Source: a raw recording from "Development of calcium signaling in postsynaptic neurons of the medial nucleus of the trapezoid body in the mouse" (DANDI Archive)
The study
The authors image calcium in neurons of the medial nucleus of the trapezoid body (MNTB), an auditory brainstem relay in which each neuron is driven by a giant glutamatergic synapse, the calyx of Held. Slices come from mice aged one day to three weeks, spanning hearing onset at about day 12, and receive transmitter receptor agonists or trains of electrical stimuli.

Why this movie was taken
It is one of many recordings comparing receptors and ages, not chosen for what it shows; it may be uneventful. NMDA, agonist of NMDA-type glutamate receptors, was applied to a slice from a female mouse at postnatal day 14; time and dose are not stored. Widefield GCaMP fluorescence brightens as calcium rises. Left: fluorescence, fixed contrast, not bleach-corrected. Right: smoothed dF/F against the first 40 s, roughly bleach-corrected using the last 40 s, background not subtracted (dark grey none, black -6.3%, white +18.9%); paired light and dark edges suggest movement, slowly darkening cells may be bleaching, and bands or uniform shifts may be optical. Motion is not corrected. 100 frames, every second raw frame, about 6 s apart, 0 to 595 s; pixels binned 4x4. Scale not recorded; the picture may be rotated or mirrored.

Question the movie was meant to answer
Does calcium in MNTB neurons at this age change when NMDA is applied, and if so when and in which cells?

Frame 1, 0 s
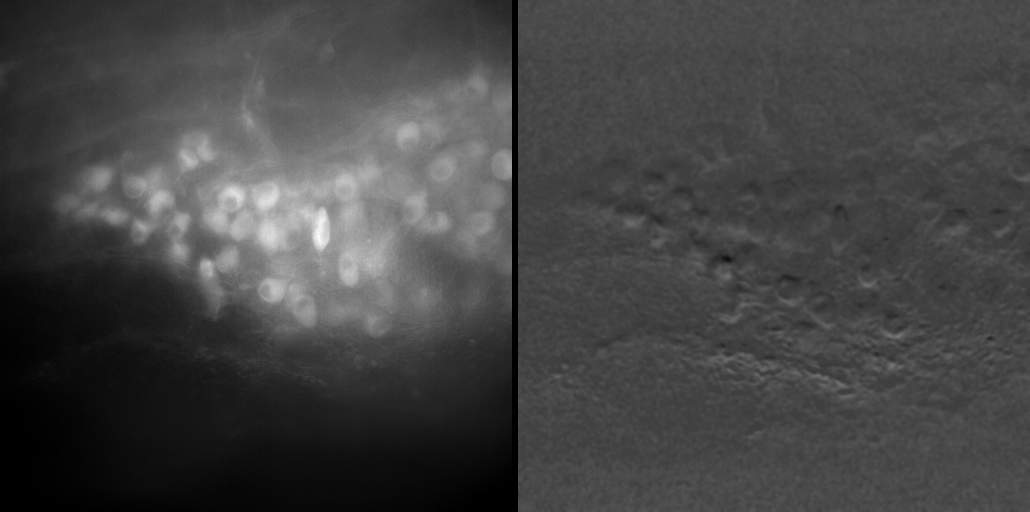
The MNTB principal neurons fill this slice as a tapering cluster of rounded cell bodies, the shape expected of cells that normally each receive one calyx of Held. The calyx wraps the soma and releases glutamate onto AMPA and NMDA receptors, so the neuron fires in precise time with sound and, in the intact brain, inhibits its targets with glycine. NMDA applied to the slice bypasses the calyx: it can open the receptors directly, admitting calcium, and any depolarization could add entry through voltage-gated channels. At P14, just after hearing onset, the outcome is uncertain. Published work differs, with one report of a developmental decrease in NMDA receptor expression at this synapse and another of NMDA currents maintained through maturation in mouse and rat (both cited in PMC5541344). After hearing onset the neurons mainly use GluN2A/2C receptors, and at rest magnesium blocks the postsynaptic receptors (PMC5541344).

The neurons now appear to be at baseline. Many somata show a GCaMP-filled cytoplasmic rim around a darker nucleus, the usual distribution in healthy cells; more evenly filled ones may be out of focus or have indicator in the nucleus. Their differing brightness probably reflects expression and depth as much as resting calcium, and the intensely bright elongated cell cannot be identified from shape alone. No soma brightens as a whole in dF/F; the paired light and dark rims indicate a small slice shift, not calcium signals.

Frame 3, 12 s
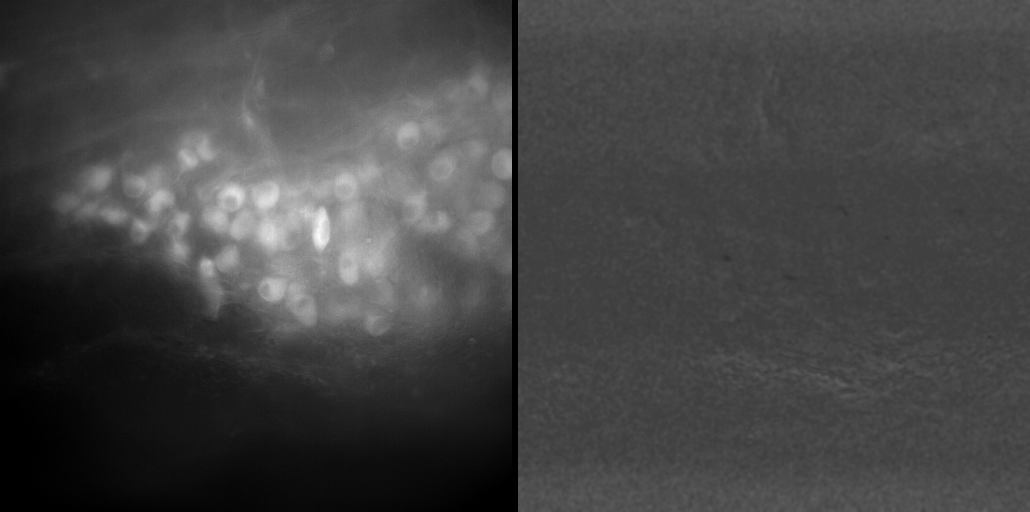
The MNTB neurons stay at a calcium baseline through these 12 s: no soma brightens as a whole, and the rimmed cells keep the same GCaMP pattern. The light and dark edges around somata and along the tissue below the cluster fade, as expected if the slice is drifting slowly toward its average baseline position; it need not be coming to rest there. That supports the earlier reading of movement rather than calcium entry, and the broad horizontal bands are too uniform across cells and background to be cellular.

Such quiet makes sense in a slice, where the calyx's axon is cut off from the cochlea and drive from the ear is lost. In other work, MNTB neurons also have low-threshold potassium channels that oppose spontaneous firing, so little voltage-gated calcium entry would be expected at rest. Brief transients could still fall between frames, and a steady calcium elevation would be hidden because these frames are part of the reference. Nothing yet indicates that NMDA is acting.

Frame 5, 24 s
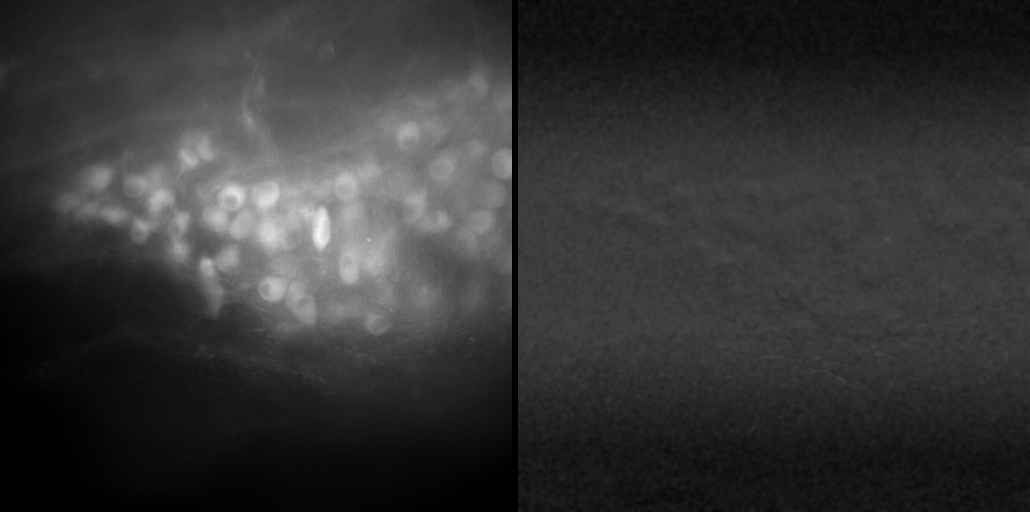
The MNTB neurons remain at their calcium baseline, with no soma rising or falling in dF/F and the GCaMP rims around dark nuclei unchanged. The dimming above and below the cluster is not a loss of calcium: it forms straight horizontal bands through whatever tissue lies there and leaves the middle of the field almost untouched, so it is probably optical. Only a change that follows individual somata can be trusted as a calcium response.

The movement edges stay faint, as expected while the slowly drifting slice lies close to its average baseline position. The pinpoint that brightens among the somata is far smaller than a cell body and is not evidence of a neuronal response. Either NMDA has not yet reached these cells, or too few unblocked receptors are opening to lift somatic calcium detectably; without the application time, this interval cannot separate the two.

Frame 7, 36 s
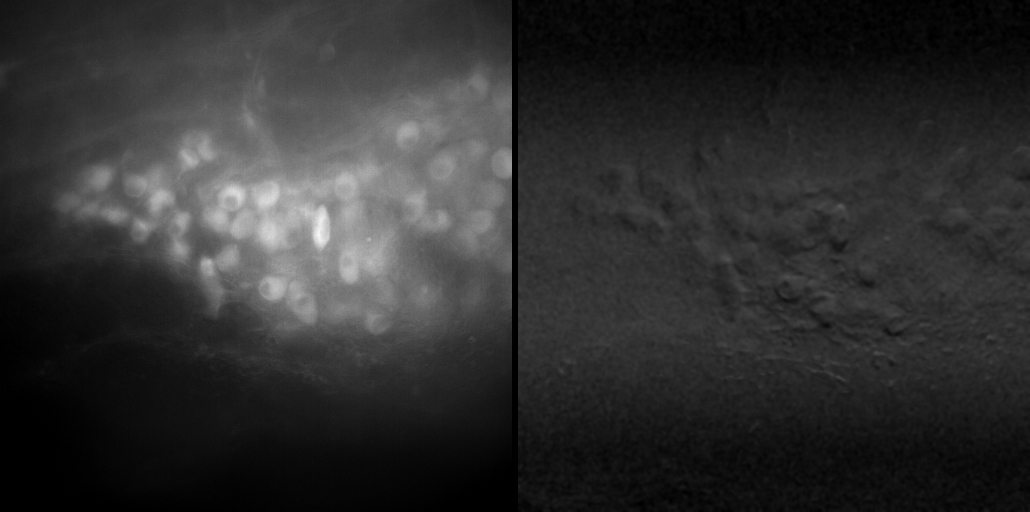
The MNTB neurons still show no calcium response, and the slice under them keeps drifting. Somata across the cluster acquire a light edge on one side and a dark edge on the opposite side by 30 s, and these edges remain at 36 s. They share roughly the same orientation in many cells, and the fibre-like strands below the cluster show them too, so the tissue is shifting together. Calcium entering a neuron should instead brighten its cytoplasm as a whole, and the GCaMP rims look unchanged. The edges were faint at 12 and 24 s because the tissue was then passing through its average baseline position, and they return as it moves beyond it.

Slow tissue relaxation or bath flow could cause such a drift; it is not evidence that NMDA has arrived. The darkening is strongest in horizontal bands above and below the cluster, crosses neurons and cell-free tissue alike, and is probably optical. A small NMDA-driven rise in a few somata could be hidden beneath these changes, but a strong response throughout the cluster is not apparent.

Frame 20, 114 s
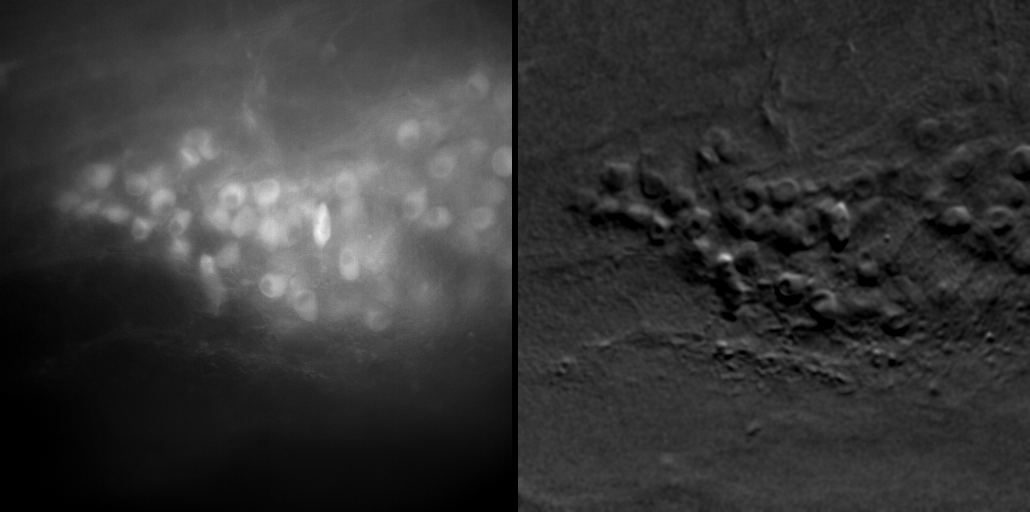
The MNTB neurons still show no calcium rise that can be separated from movement, while the slice drifts steadily in one direction. The light and dark edges on somata strengthen throughout from 36 to 114 s, without a sign that the movement is stopping. Fibre-like strands below the cluster and the process-like structure above it develop them too, so neurons and neuropil are being displaced together. The brightest spot, at one end of an elongated cell on the cluster's lower margin, is paired with darkening at its other end, which fits displacement better than local calcium entry.

Several somata also look darker across their interiors. This probably reflects bleaching or a small focus change, since some GCaMP rims look sharper and others blurrier; a fall in resting calcium cannot be excluded. Gradual, sustained drift suggests slow slice relaxation more than a single jolt. If NMDA is already present, its receptors are not producing a strong, shared somatic response, but weak entry could be masked.

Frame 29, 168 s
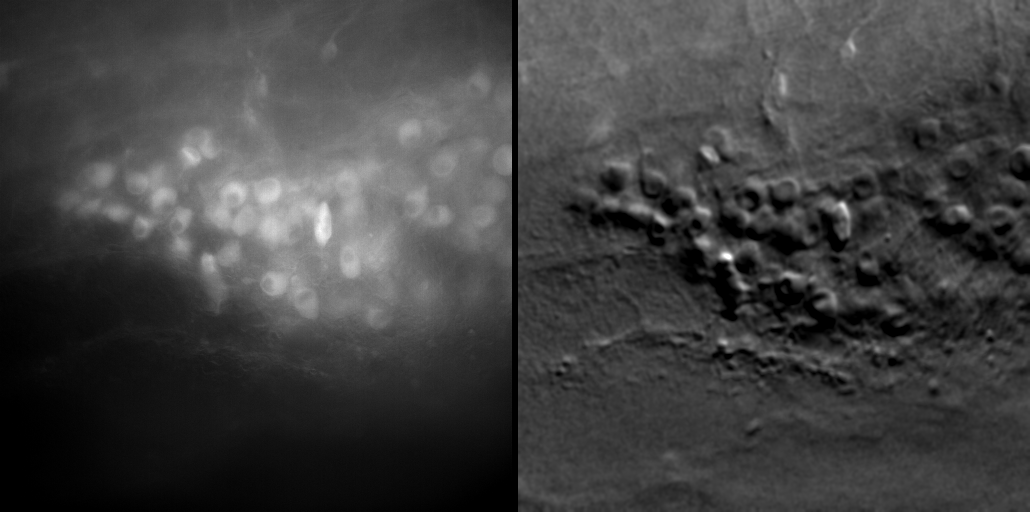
Calcium now appears to be rising in cells and neuropil above the MNTB cluster, the first change here that looks like a response to NMDA. Through 156 s the tissue shows little beyond the same drift. By 168 s a small cell with thin processes stands out in both fluorescence and dF/F, an elongated cell body beside the process-like strand lights up, and the surrounding neuropil brightens diffusely. This follows cell shapes and lacks matching dark edges, so movement alone does not explain it; the broader haze could include out-of-focus or scattered light.

NMDA receptors on these cells and dendrites probably admit calcium, with depolarization recruiting voltage-gated channels, though activity spreading through local circuits could contribute. Most principal neurons keep their drift edges and dark interiors without a clear rise. One cell on the cluster's upper margin brightens inside and may be responding. The difference could reflect earlier drug arrival above the cluster, or fewer available NMDA receptors and stronger potassium conductances in principal neurons.

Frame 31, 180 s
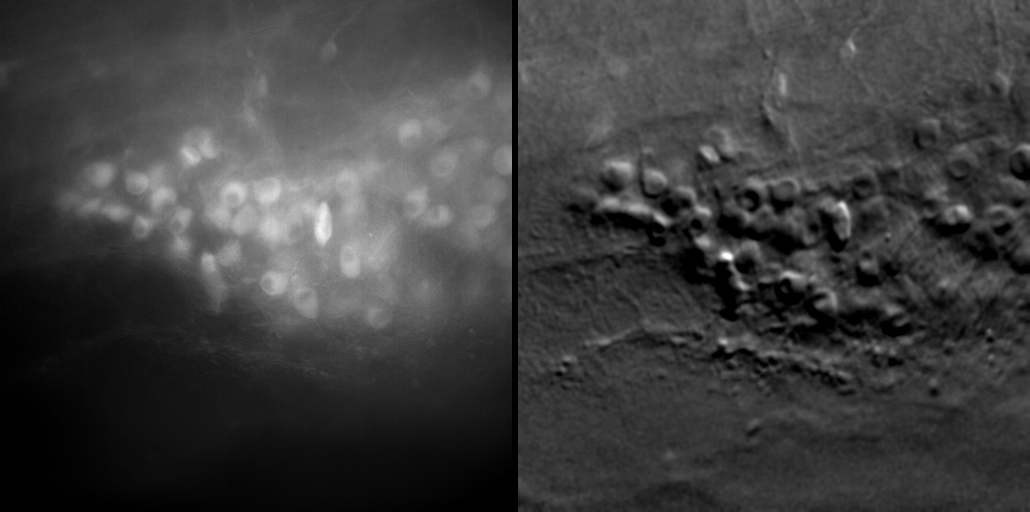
Calcium now appears to rise in principal neurons at the tapered end of the MNTB. Two neighbouring somata brighten across their cell bodies, in raw fluorescence as well as dF/F: one begins by 168 s and the other by 174 s, and by 180 s they stand roughly 5 to 7% above their level before 156 s. Drift should leave paired edges rather than fill a soma, so calcium entry is the better explanation. A climb over 12 to 18 s suggests NMDA receptor current progressively relieved of magnesium block by depolarization, probably with voltage-gated entry; local synaptic drive is also possible.

A soma at the opposite end's upper margin may be brightening too, but most principal neurons keep dark interiors. The upper-margin cell suspected at 168 s holds its signal, and the small cell and elongated body above the cluster remain bright. The diffuse signal above the cluster has eased by about a third while the tissue below it hardly changed. It spread along a slanted front, unlike the horizontal optical bands, so calcium in neuropil and out-of-focus cells probably contributes. Onset above the cluster and then at its nearest, tapered end would fit a drug front entering from that side, although receptor number or excitability could also differ.

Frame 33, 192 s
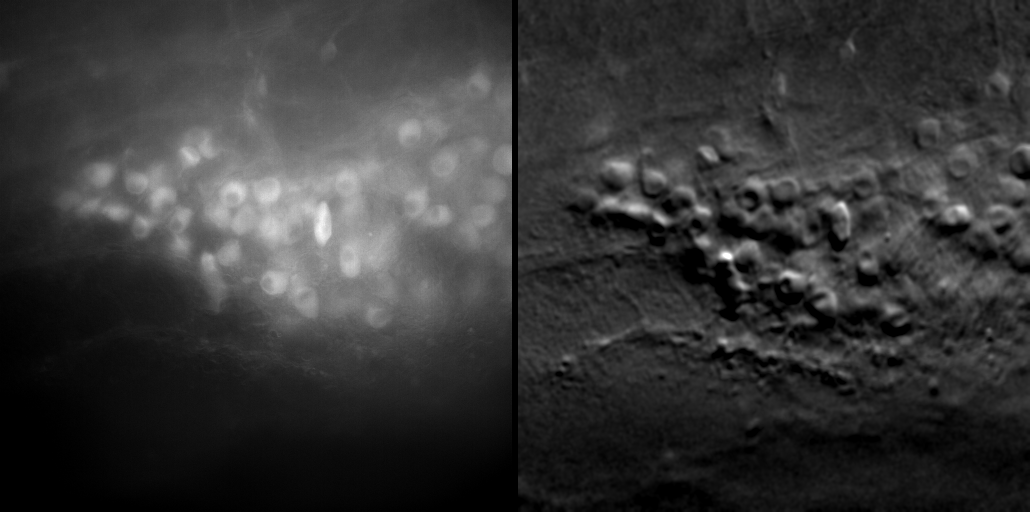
Calcium is now rising in more principal neurons at the wide end of the MNTB. Between 180 and 192 s, several somata along its upper margin lighten across their interiors in dF/F, and a bright soma nearer the middle of that end strengthens. They do so while the tissue around them darkens, so neither drift nor the broad optical dimming explains it well. The two tapered-end neurons stay bright, and neighbours there join them, which suggests sustained calcium entry rather than a single burst of spikes.

This progressive recruitment would fit NMDA diffusing into the slice and slowly depolarizing neurons until magnesium block eases, with voltage-gated channels probably adding calcium. Central and lower somata mostly show drift edges, but once the movement is followed some of them are 3 to 5% above their level at 156 s, so a weak response may be starting there; scattered light from brighter neighbours could contribute.

The small cell and elongated body above the cluster look fainter because a dimming band crosses that tissue. They still stand out from their surroundings nearly as much as at 180 s, so their calcium probably remains raised.

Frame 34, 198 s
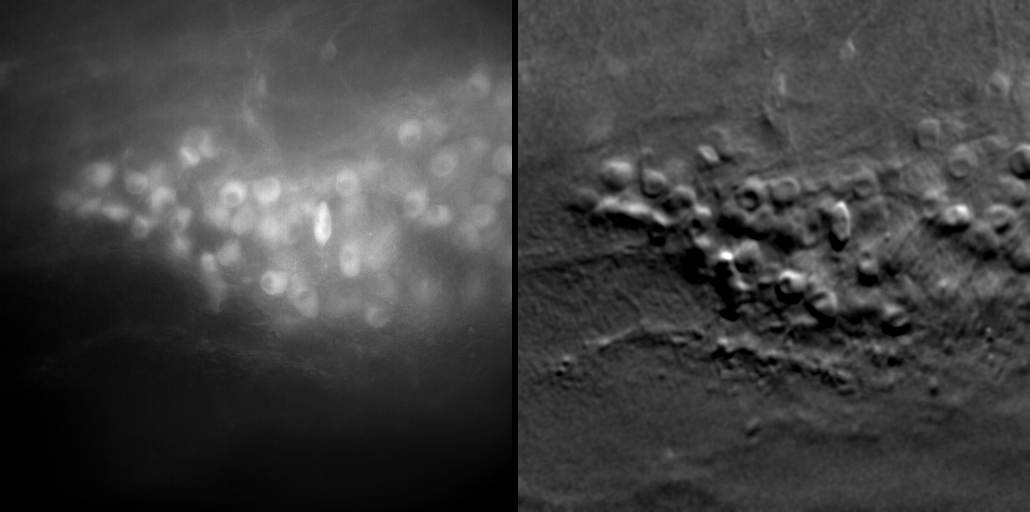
The MNTB neurons broadly keep the calcium pattern they had at 192 s, with no clear wave of new recruitment. The two tapered-end somata hold their level and the responding cells at the wide end are still edging up. Where the signal is steady, entry is probably balanced by extrusion and uptake. NMDA receptors that stay open under continued agonist could maintain such a plateau, although slow GCaMP decay would also prolong it over 6 s.

One rounded soma on the cluster's lower margin brightens along its upper rim and partly inside, more than its neighbours. When the drift is followed its signal still rises, from about 3 to 5% above its level at 156 s, so it is probably starting to respond; its dark lower edge is a movement edge, and a focus change remains possible.

The general brightening includes cell-free tissue below the cluster and reverses the recent dimming, so it is probably optical. The small cell and elongated body above the cluster brighten with it and remain distinct from their surroundings.

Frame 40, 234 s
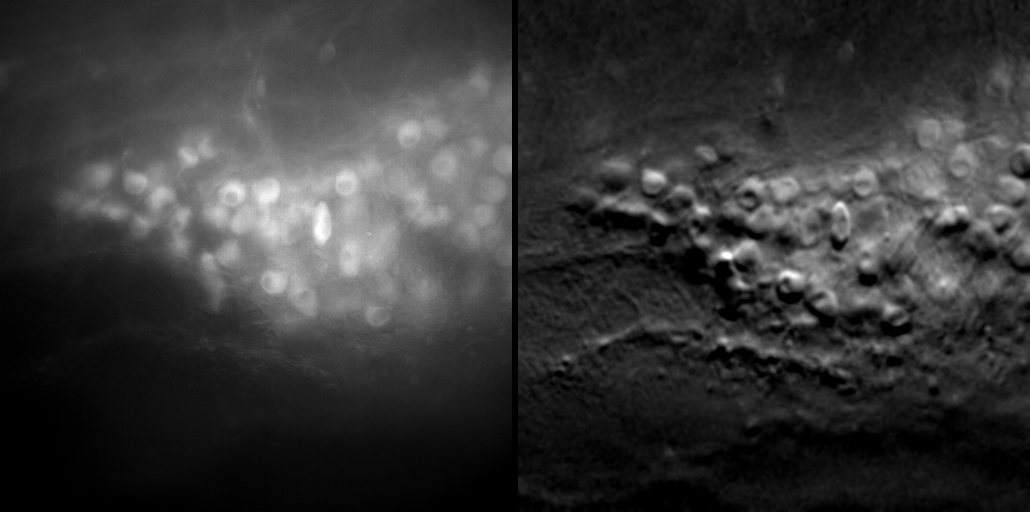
Calcium is now climbing across the middle and wide end of the MNTB, most clearly in a group of neurons along the upper margin of the wide end. From about 216 s their somata lighten progressively, with a diffuse glow between them, and by 234 s the strongest reach roughly 10 to 12% above their level at 156 s. The rise precedes the broad optical dimming at 234 s. Somata at the middle of the upper margin and centrally follow at about 5 to 9%. Their drift edges persist, but their interiors still gain when the movement is followed. This broad, gradual rise probably reflects sustained NMDA receptor entry, with voltage-gated channels adding calcium as the cells depolarize. The glow may come from dendrites, deeper responding cells or scattered light, so part of any one soma's rise may belong to its neighbours.

At the tapered end, one soma fills in further by 234 s, in raw fluorescence too, while its neighbour has dimmed by about half since 198 s. Calcium may be cleared in one as entry increases in another, though focus could contribute.

At 234 s itself the dimming lies in bands above and below the cluster. It exaggerates the cluster's contrast and makes the small cell above look fainter than it is.

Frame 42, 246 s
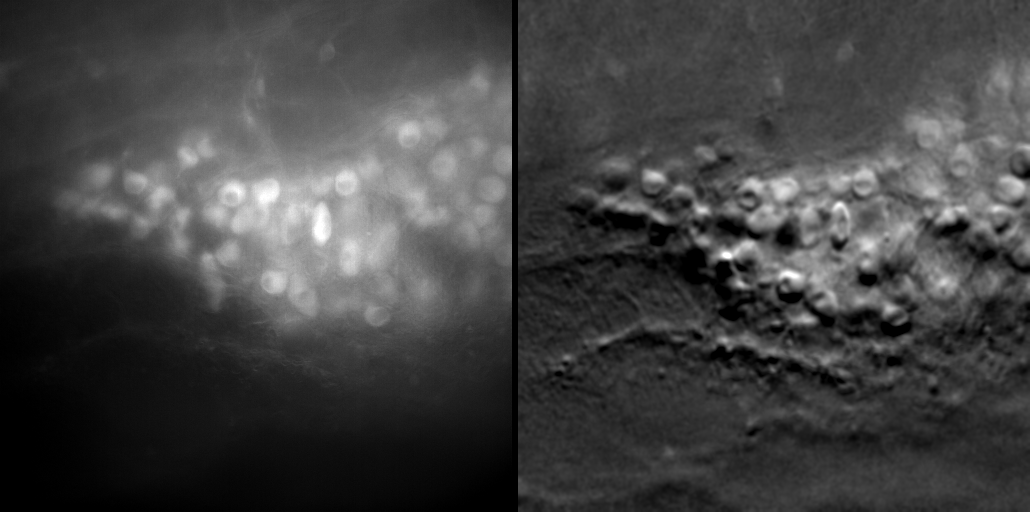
Calcium is now rising further in MNTB principal neurons around the middle of the cluster, near the bright elongated cell. Between 240 and 246 s several somata along the upper margin and just beneath it lighten across their interiors in dF/F, while tissue above the cluster hardly changes, so this step is not just the optical recovery seen at 240 s. A soma at the far wide end also brightens. Continued recruitment probably reflects NMDA reaching more cells, or slow depolarization easing their magnesium block, with voltage-gated entry adding to it. The upper wide-end group keeps its high, diffuse glow, and the filled tapered-end soma eases only slightly.

One central neuron does the opposite. Its soma, evenly bright from the start, had risen modestly with its neighbours by 234 s; within 12 s it then loses about half of its brightness above the surroundings, in raw fluorescence as well as dF/F. The somata around it stay in view and keep brightening. A rapid loss in one cell at the height of the response could mean that its membrane has failed and GCaMP is leaking out, or that it has swollen and diluted the indicator. NMDA makes cultured cortical neurons swell (PMC3758302). The whole slice lurches very slightly at 240 s, so this cell moving out of the plane is also possible.

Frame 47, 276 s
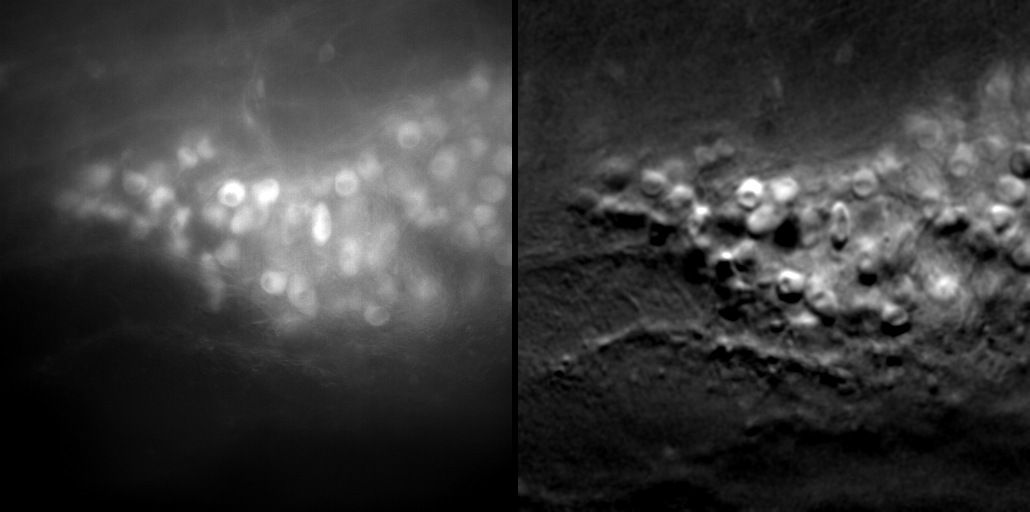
Calcium is climbing steeply in one principal neuron at the middle of the MNTB's upper margin. Its cytoplasmic rim had been rising slowly since about 190 s; it accelerates after 240 s and peaks near 16 to 17% above its level at 156 s by 270 to 276 s, in both raw fluorescence and dF/F. The adjacent soma reaches about 15%. Two somata at the base of the tapered end, which had gained only about 3 to 5%, jump to 10% or more between 258 and 276 s, and a soma low in the wide end climbs to about 13%. This staggered pattern fits NMDA receptor entry amplified once each cell depolarizes enough to ease magnesium block and open voltage-gated channels.

Elsewhere the early responders level off or ease. The filled tapered-end soma falls only slightly, and one soma of the upper wide-end group fades a little before the optical dimming at 276 s, while its neighbours hold. Clearance, receptor desensitization or focus could explain these small declines.

The central soma that began to darken at 240 s has lost about four fifths of its brightness above the surroundings by 276 s. A smooth loss over some 36 s, with neighbours still sharp and bright, fits leakage or dilution of GCaMP in a swelling or failing cell; movement of that one cell out of the plane remains possible. A fall in calcium is unlikely when the cells around it are rising.

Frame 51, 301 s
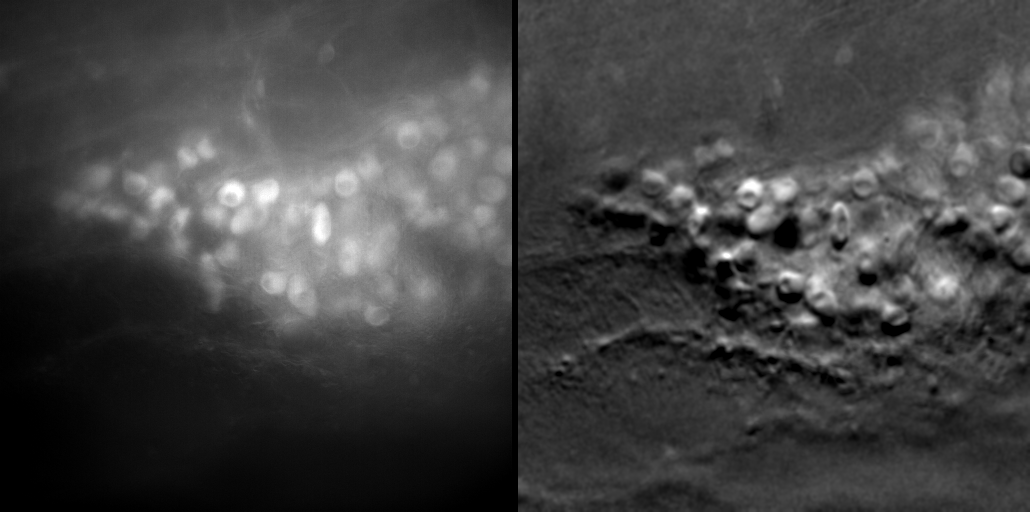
Calcium is holding or easing in the MNTB neurons, with no clear new recruitment over these 25 s. The neuron that rose steeply at the middle of the upper margin stays well above baseline, though its cytoplasmic rim dims modestly by 301 s, and the soma low in the wide end remains bright. Such a slow decline after a fast rise suggests that NMDA receptor and voltage-gated entry still nearly match extrusion and mitochondrial uptake, with desensitization perhaps tipping the balance.

A rounded soma on the lower margin, bright along its upper side at 276 s, fades progressively in fluorescence and dF/F while the surrounding tissue does not darken. Calcium is probably falling there, though its persistent dark lower edge leaves some room for displacement or focus change.

The broad lift at 282 s lies in the bands above and below the cluster and is probably optical. The darkened central soma stays dark while its neighbours remain bright, which supports a lasting loss of indicator or of the cell from the plane rather than a brief calcium dip.

